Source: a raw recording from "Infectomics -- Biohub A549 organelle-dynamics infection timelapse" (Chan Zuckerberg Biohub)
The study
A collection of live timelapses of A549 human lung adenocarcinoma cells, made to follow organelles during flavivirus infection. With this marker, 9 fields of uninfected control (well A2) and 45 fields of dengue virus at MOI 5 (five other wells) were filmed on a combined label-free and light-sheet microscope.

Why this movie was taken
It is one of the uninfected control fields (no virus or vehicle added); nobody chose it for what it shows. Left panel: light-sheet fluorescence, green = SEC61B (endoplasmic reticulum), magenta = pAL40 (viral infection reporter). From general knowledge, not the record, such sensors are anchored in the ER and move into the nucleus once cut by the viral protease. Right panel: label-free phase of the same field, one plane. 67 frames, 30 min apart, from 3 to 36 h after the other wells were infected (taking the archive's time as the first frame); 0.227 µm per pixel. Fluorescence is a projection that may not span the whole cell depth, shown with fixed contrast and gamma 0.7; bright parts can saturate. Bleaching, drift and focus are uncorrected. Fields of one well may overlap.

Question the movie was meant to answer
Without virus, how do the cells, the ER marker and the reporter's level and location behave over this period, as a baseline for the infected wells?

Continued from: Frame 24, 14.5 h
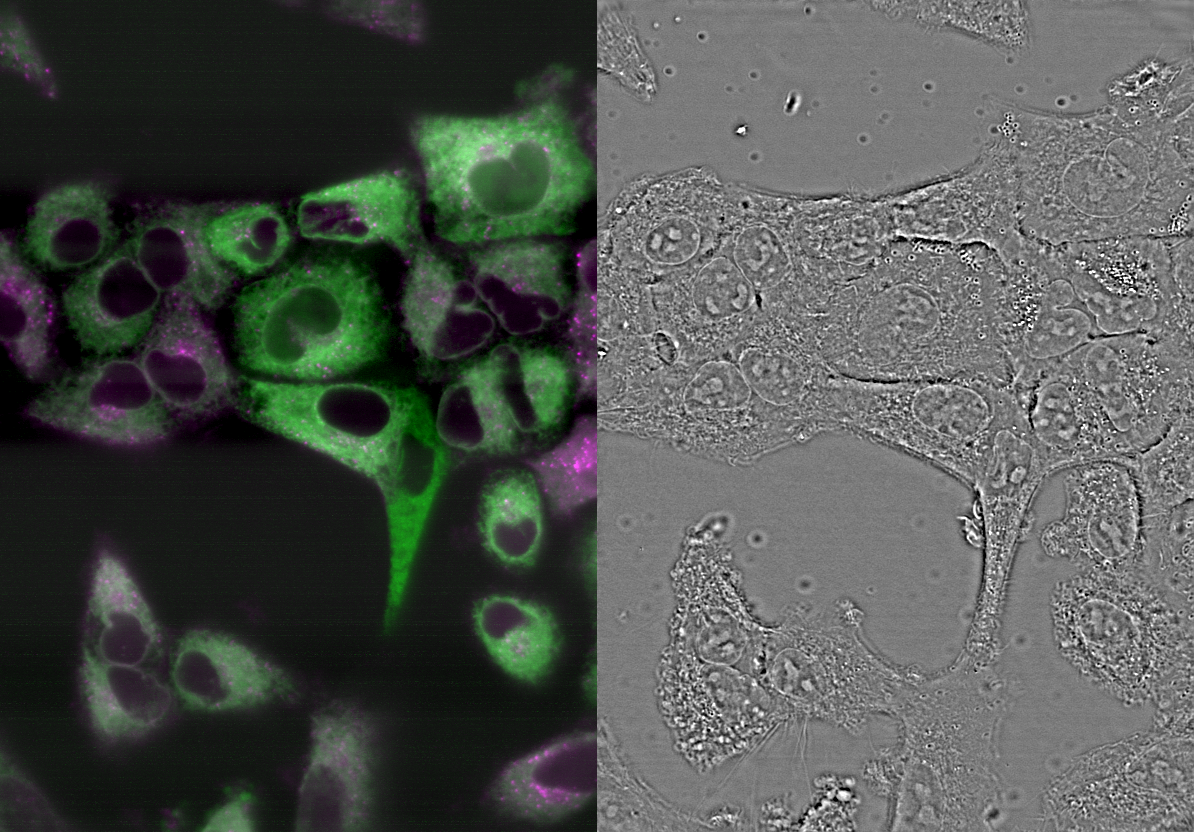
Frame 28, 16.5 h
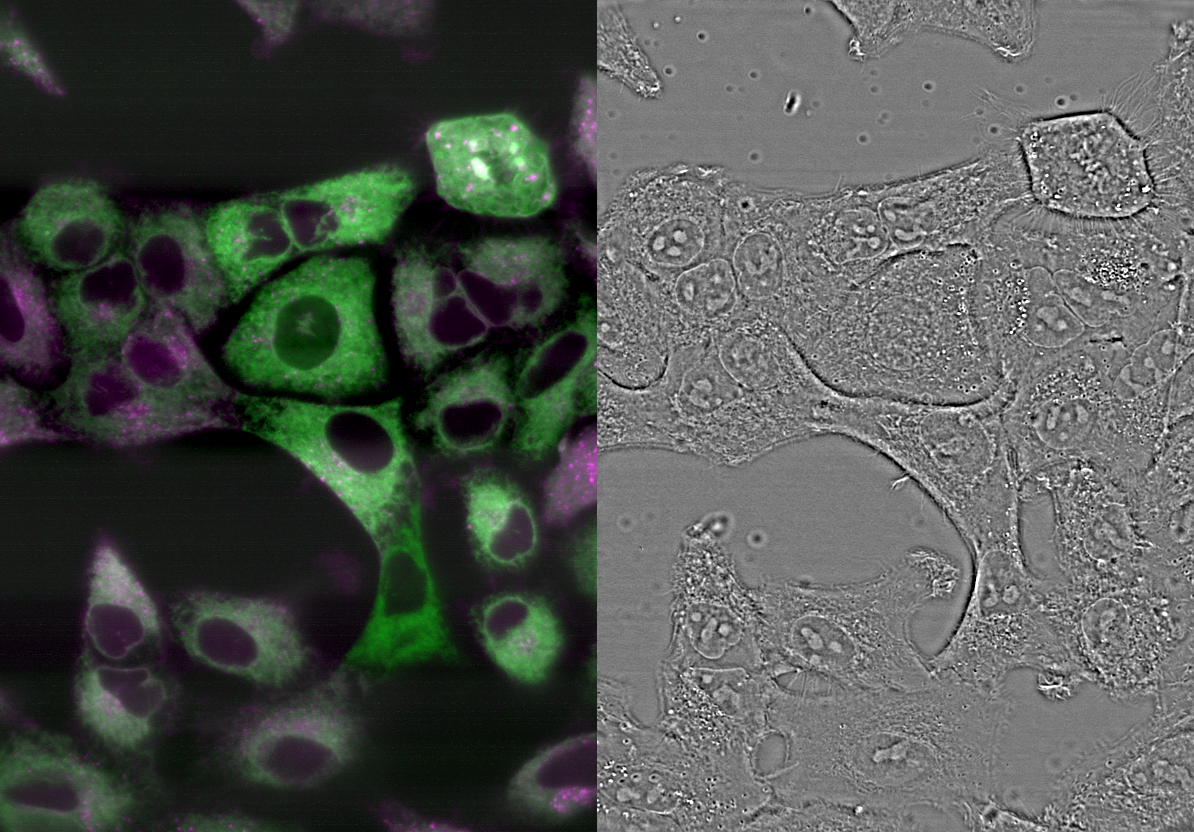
The uninfected cells keep cycling: the large SEC61B-bright cell at the island's upper corner enters mitosis between 16.0 and 16.5 h. Its nuclear notch shifts around the rim beforehand, suggesting nuclear rotation or a moving juxtanuclear region. By 16.5 h the cell has contracted onto retraction fibres and lost its nuclear outline; SEC61B forms intense patches around a darker centre, probably packed mitotic ER. The bright cell in the island's middle draws in its edges while its notched nucleus rounds, with transient internal SEC61B folds. It may be approaching mitosis, but its envelope persists.

I should revise my doubt about migration: between 15.0 and 16.5 h the reporter-poor daughter's nucleus moves roughly 30 µm down its process, and its front broadens.

The rod-shaped nucleus becomes oval as its cell pulls away from its neighbour, supporting compression as the cause. The blebbing cell's fate remains unresolved. pAL40 puncta coarsen in the mitotic cell. One left-hand interphase nucleus brightens in pAL40, from about 0.6 to 0.85 of its cytoplasm between 15.5 and 16.5 h, while SEC61B there stays near 0.1. That mismatch argues against overlying cytoplasm and suggests some reporter in the nucleus without virus, though still below the cytoplasm.

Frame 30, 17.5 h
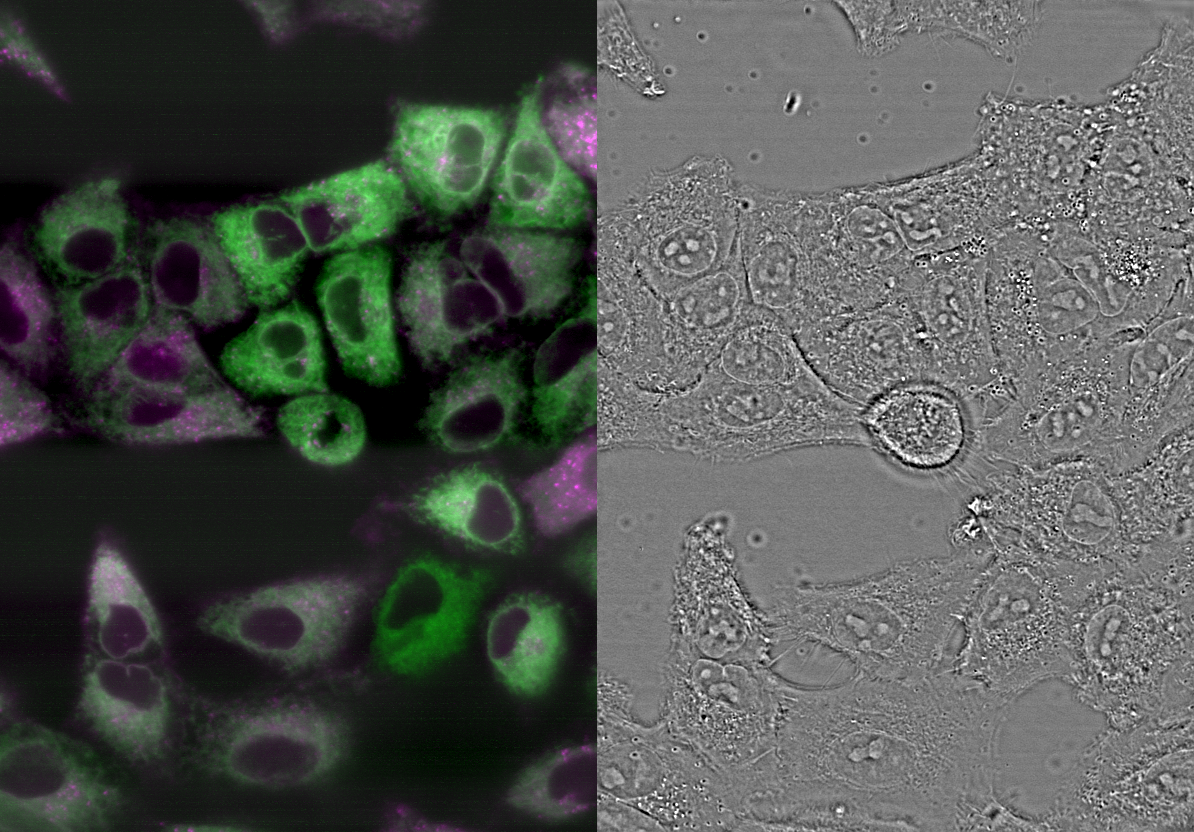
The island keeps cycling, with three neighbours at successive stages of division. The upper-corner cell has divided by 17.0 h, and by 17.5 h its daughters' narrow nuclei have enlarged into folded or lobed ones. The bright middle cell was indeed approaching mitosis: its envelope is intact at 16.5 h, it is compact on retraction fibres around a dark centre at 17.0 h, and it forms two daughters with outlined nuclei by 17.5 h. One has a separate-looking ER-bordered compartment, a lobe or micronucleus. The flat cell below then rounds, with SEC61B surrounding an irregular dark centre, probably chromosomes and spindle.

As that cell withdraws, the reporter-poor cell becomes broader and less stretched, perhaps because its neighbour no longer pulls on or crowds it.

pAL40 puncta cluster beside the upper daughters' new nuclei. The new nuclei of both bright families carry haze that includes SEC61B. Their mothers' nuclei had the same haze while flat, so it is not simply a product of rounding and thickness. The haze over one left-hand nucleus is pAL40-rich but not new, and SEC61B there is almost absent, so a modest nuclear reporter signal belongs to the uninfected background.

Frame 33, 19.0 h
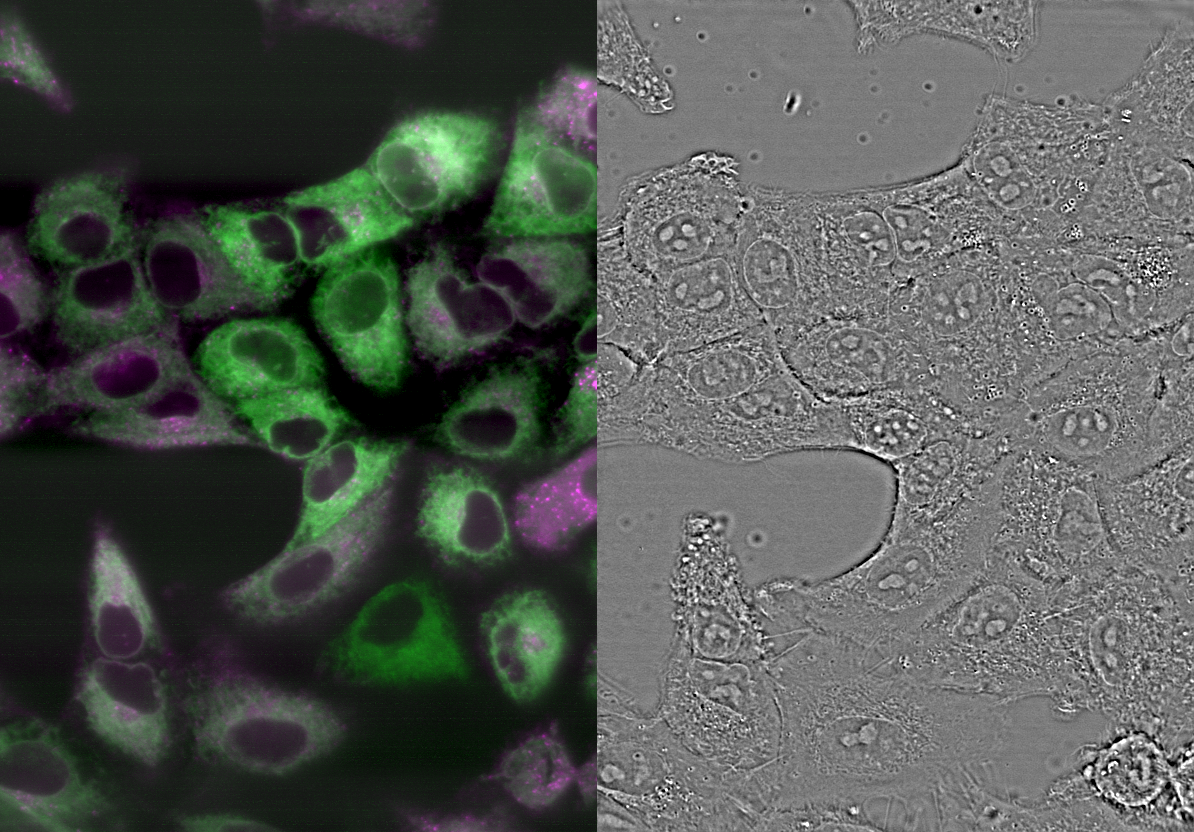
The flat island-edge cell completes division, confirming that its dark ER-free centre was mitotic. By 18.0 h it is two round daughters with small, irregular nuclei; by 18.5 h SEC61B outlines larger nuclei, and by 19.0 h both cells are spreading. Meanwhile the formerly isolated spindle-shaped cell below advances and meets the outer daughter, so the island and lower cells now share a smooth, concave free edge, probably under contractile tension.

Nuclei from the previous divisions keep expanding. In the middle daughter, the separate-looking compartment adjoins the main nucleus at 18.0 h and merges into one bean shape by 19.0 h, so it was a lobe, not a micronucleus. The upper daughters' folded nuclei also smooth out.

At the lower corner, a pAL40-rich cell contracts by 18.5 h and by 19.0 h is rounded beside a second round body, probably a dividing pair. pAL40 puncta remain cytoplasmic in the new daughters, and the left-hand nuclear haze does not intensify.

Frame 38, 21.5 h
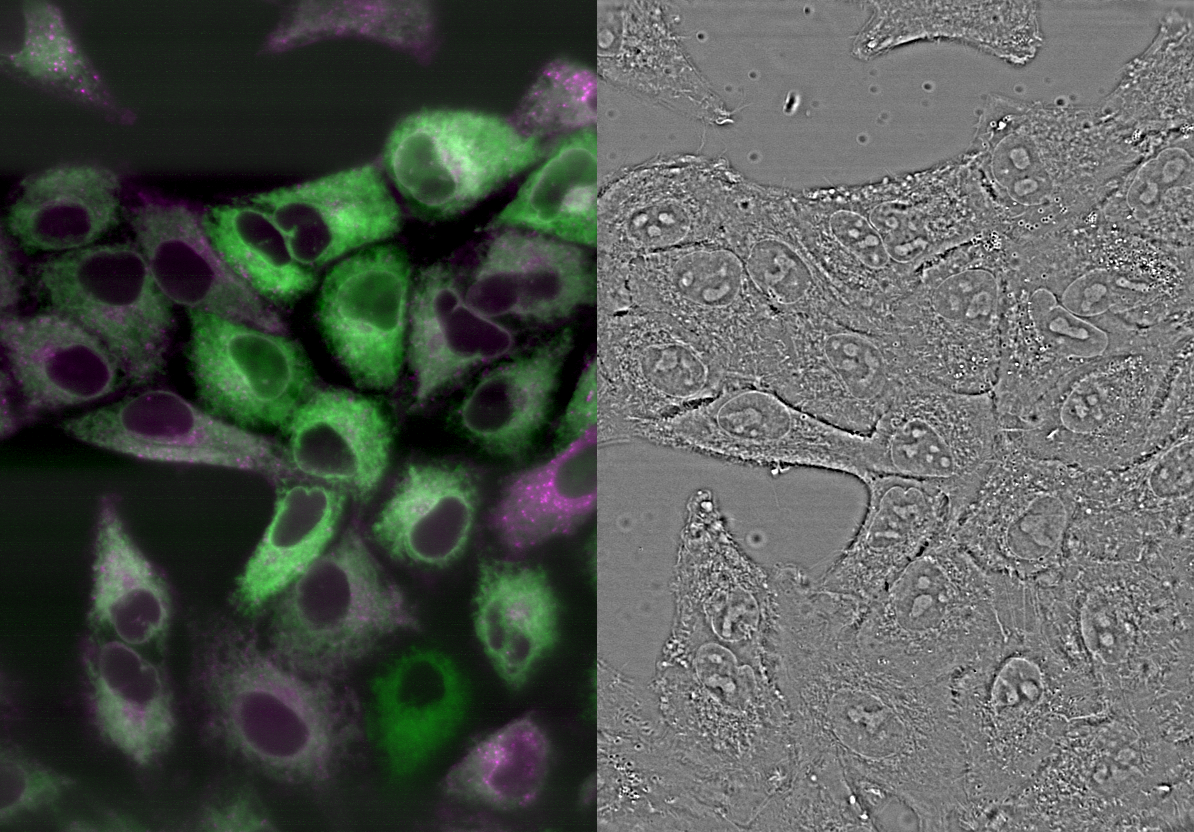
No new mitosis is obvious in this interval; the uninfected cells mainly spread and rearrange after division. At the lower corner, the rounded pAL40-rich cell flattens between 19.0 and 19.5 h and then shows a nucleus beside clustered puncta, as expected for a post-mitotic daughter, although its presumed sister is not clearly visible.

The island-edge daughters draw apart after 20.5 h. The outer one extends along the free edge while the former spindle-shaped cell retreats behind it and broadens, so neighbours trade places at the boundary. A left-hand cell likewise stretches along this edge toward the inner daughter. The outer daughter's envelope becomes notched, probably by local mechanical stress or incomplete smoothing after division. The reporter-poor cell and its nucleus advance toward the lower edge as its cell body compacts.

The left-hand pAL40 nuclear haze weakens by 21.5 h, so it is not progressive. A very reporter-bright cell entering from the right has a comparatively pAL40-poor nucleus, showing that high expression alone need not cause nuclear accumulation.

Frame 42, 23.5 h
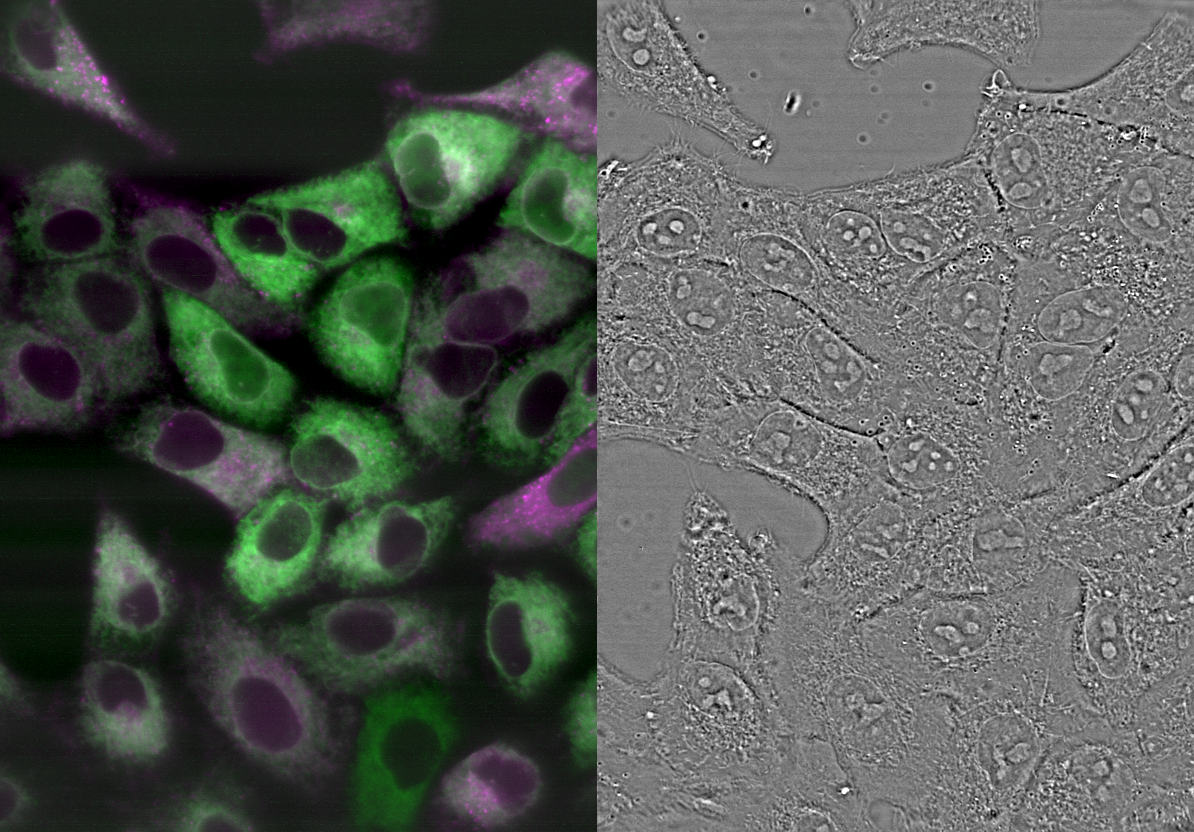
Cells move and relax their nuclei in this interval; I see no new mitosis. On the island's right side, the adjoining bilobed nucleus becomes one oval by 22.5 h, while the nucleus beside it gradually takes in its small lobe and is nearly smooth by 23.5 h. The outer island-edge daughter also shortens and loses its envelope notch. These reversals favour mechanical deformation over lasting nuclear damage.

The left-hand cell stretched along the free edge withdraws its long tail as its nucleus advances and its body broadens against the inner daughter, completing a migration step. The lower-left pair draws apart, and the reporter-rich cell at the upper right extends a thin process along the island margin. The reporter-poor cell keeps moving toward the lower edge and spreads.

pAL40 puncta gather beside the very reporter-bright cell's nucleus at 22.5 h, then disperse; that nucleus remains comparatively pAL40-poor, and no other nucleus shows a sustained rise.

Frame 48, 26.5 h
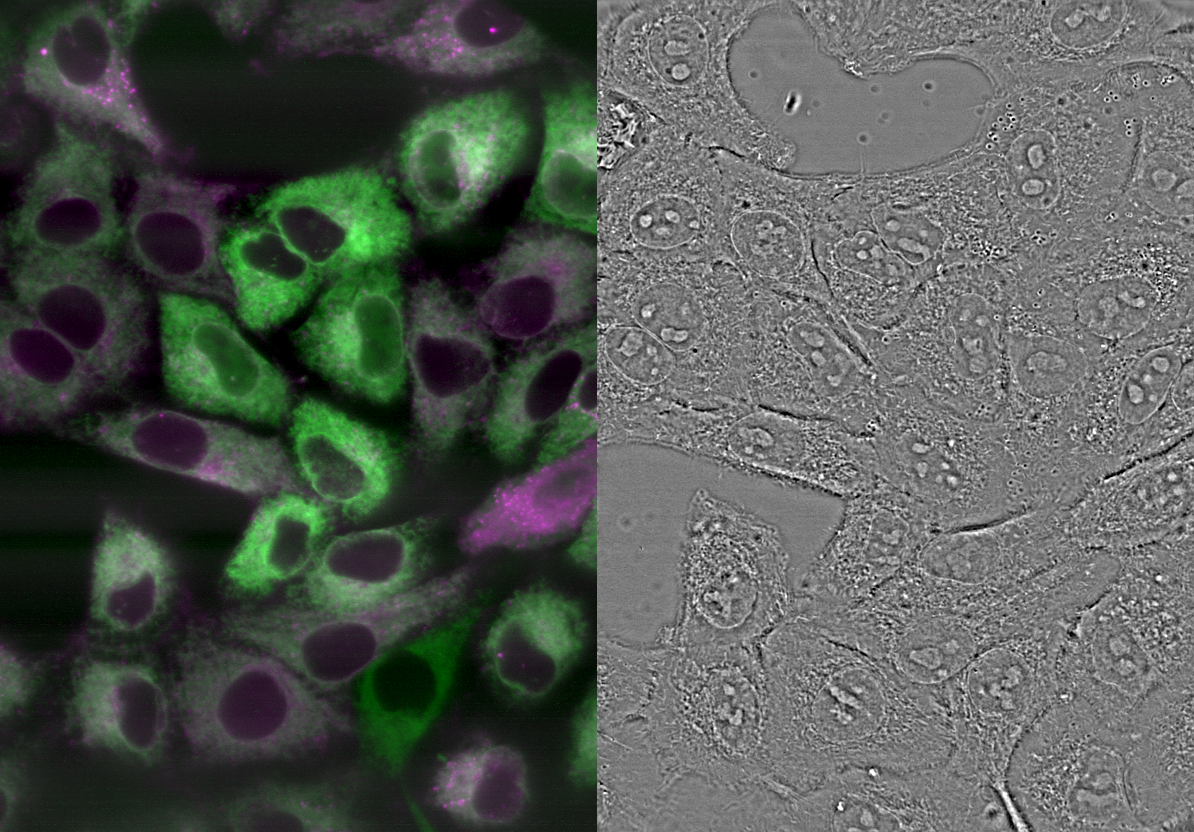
The uninfected cells mostly migrate and reshape nuclei here; I see no clear mitosis. The reporter-poor cell reverses: after 25.0 h its body narrows and its nucleus shifts back toward the island, leaving a long tail toward the lower edge, so its earlier advance was not persistent. The upper-right pAL40-rich cell leaves the island margin from 25.0 h and spreads across the gap, which narrows into an enclosed pocket.

The outer island-edge daughter draws in transiently, with blebs or vesicles along its free margin at 26.0 h that are gone by 26.5 h. Its nucleus narrows and indents meanwhile, probably from contractile or neighbour forces. Fine SEC61B-positive strands enter one upper daughter's nucleus, probably envelope folds.

A compact granular body at the left margin by 26.5 h could be a mitotic or dying cell. pAL40 remains cytoplasmic; several lower and right-hand nuclei darken. The very bright cell's nucleus becomes less distinct, probably beneath cytoplasm, without clear accumulation.

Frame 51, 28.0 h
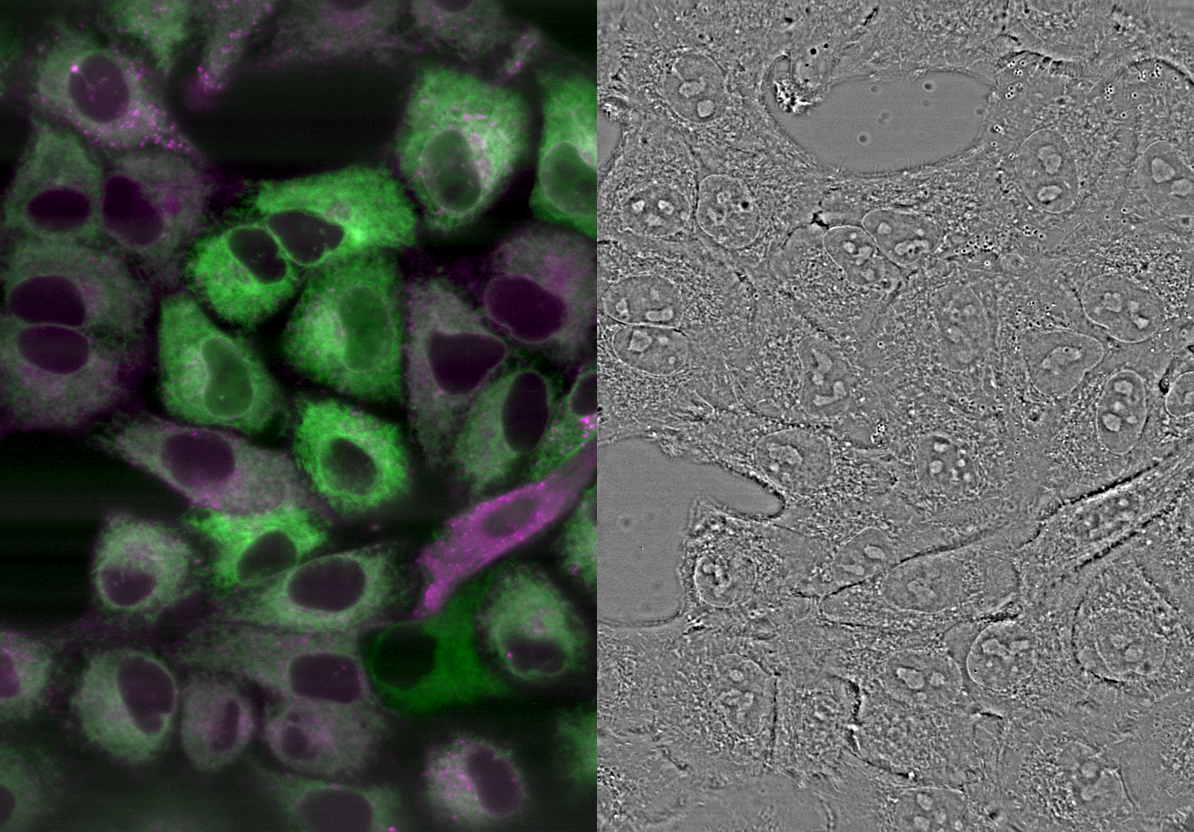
The culture is still proliferating: the large, flat cell at the lower centre divides after a stretch with no clear mitosis. Its nucleus is still outlined at 27.0 h; by 27.5 h the cell is round, with SEC61B surrounding an irregular dark centre that probably holds the chromosomes, and by 28.0 h two flattening daughters have small, re-outlined nuclei. The cell can be followed back to the lower isolated division at 6.5 h, giving a cycle of about 21.5 h. Its daughters' nuclei carry some reporter haze, as earlier new nuclei did before darkening.

The outer island-edge daughter spreads sideways along its neighbour and its indented nucleus becomes oval, supporting a reversible mechanical cause, while both free gaps narrow. The reporter-poor cell withdraws its long tail by 27.0 h, then broadens as its nucleus shifts toward the island. The very pAL40-rich cell elongates toward it, and its nucleus reappears dimmer than the cytoplasm, so the earlier loss of contrast was not lasting nuclear entry.

The granular body is gone from the left margin by 27.0 h, and similar material later appears at the upper gap, favouring loose dead material over mitosis.

